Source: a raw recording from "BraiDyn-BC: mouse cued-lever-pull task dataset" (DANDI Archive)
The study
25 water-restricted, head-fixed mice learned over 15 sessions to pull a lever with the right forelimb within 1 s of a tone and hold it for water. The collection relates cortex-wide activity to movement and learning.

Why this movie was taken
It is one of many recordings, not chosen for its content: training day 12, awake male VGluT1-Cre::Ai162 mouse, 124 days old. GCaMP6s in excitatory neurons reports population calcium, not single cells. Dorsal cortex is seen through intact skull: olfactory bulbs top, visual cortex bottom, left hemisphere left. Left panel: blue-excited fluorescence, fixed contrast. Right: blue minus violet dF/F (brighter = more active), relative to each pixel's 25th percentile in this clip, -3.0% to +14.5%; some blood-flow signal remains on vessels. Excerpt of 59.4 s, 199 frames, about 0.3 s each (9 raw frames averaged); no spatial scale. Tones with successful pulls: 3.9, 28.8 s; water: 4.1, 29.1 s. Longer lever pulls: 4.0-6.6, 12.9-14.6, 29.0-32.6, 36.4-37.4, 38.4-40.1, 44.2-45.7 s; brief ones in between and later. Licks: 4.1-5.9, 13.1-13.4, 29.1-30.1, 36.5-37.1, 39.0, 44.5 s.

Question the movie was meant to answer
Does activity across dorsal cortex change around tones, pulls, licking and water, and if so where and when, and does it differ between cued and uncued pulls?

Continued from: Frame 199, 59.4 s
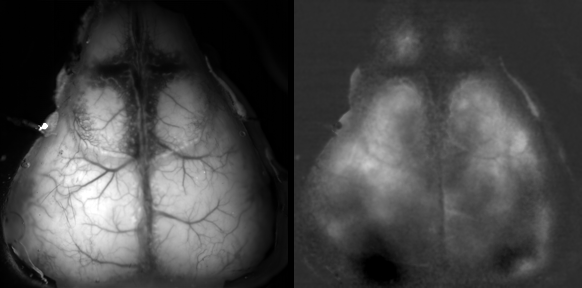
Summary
The mouse's dorsal cortex works as linked maps whose excitatory neurons alternate between quiet spells and broad, two-sided activation. Frontal motor cortex probably drives limb and mouth while somatosensory cortex receives touch and body-position input; GCaMP6s reports their summed firing with a lag.

Somatosensory and frontal cortex were mostly quiet before the first tone, then activated with tone, pull and licking (3.9-4.2 s). In the second cued trial they stepped up at 27.9 s, before the tone, and surged at 29.1 s. Parietal patches, probably limb and trunk cortex, carried both holds and collapsed after release (7.2-8.1 and 33.0-33.9 s). Uncued pulls engaged similar areas (13.2-14.1, 36.9, 39.0 and 44.4-45.0 s). Frontal cortex usually quieted first, often by about half a second, and visual cortex sometimes stayed active, as at 15.6 s.

Bouts near 18-21 and 52-56 s accompanied brief uncued pulls without licking, so neither cue nor reward was required. At 42.6 s, and more strongly at 56.7-57.6 s, a visual burst gave way to midline activity while somatosensory cortex fell silent; by 59.4 s frontal and somatosensory cortex had re-engaged as another pull began, leaving probable primary visual cortex partly suppressed.

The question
Partly. Activity clearly changes around pulls: frontal, lateral somatosensory and parietal areas rise on both sides in cued (4.2, 29.1 s) and uncued pulls (13.2, 36.9, 44.4 s), then fade around or after release. The left bias is modest (10.7 against 7.5% at 6.0 s, 14.0 against 10.8% at 30.9 s). Tone, pull, licking and water fall too close together to separate, but the rise at 27.9 s precedes them all. Over the clip frontal and limb cortex track the body-movement sensor closely (correlation 0.75-0.89 in 2 s steps), visual cortex weakly (about 0.4). In another mouse, one missed tone without licks left frontal cortex flat, which also points to movement or arousal rather than the tone. Bilateral posterior activity was strongest with two uncued pulls (14.1-15.0, 39.3 s) but absent at 36.9 s, and cued pulls raised right posterior cortex (4.8, 30.0 s). Two cued trials cannot establish a difference, and one session cannot show learning.

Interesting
1. Probable primary visual cortex sank below baseline inside an active ring (57.3-59.1 s), then recovered unevenly (59.4 s); a weaker version followed the 42.6 s burst. Local inhibition or lost visual input could explain it. I am fairly sure of the pattern, which is also in the uncorrected fluorescence, but not of the cause. Retinotopic mapping, darkness and interneuron recordings would test this.

2. An oblique band from parietal to posterolateral cortex appeared during holds, before release (6.6, 31.5, 39.9 s), and again with a brief pull at 47.4 s. It could carry whisker, trunk or postural input. Confidence is moderate for its recurrence, low for its source. Body and whisker video, sensory mapping and whisker trimming could identify it.

3. The olfactory bulbs dissociated from cortex: they dipped during both drinking episodes (5.4, 30.0 s) but also without licking at 36.0 s, stayed bright after the 44.5 s lick, and were low during the 56.1 s cortical activation. Breathing may drive them independently. The dissociation is fairly clear, the breathing link speculative; a nasal thermistor and brief naris block would test it.

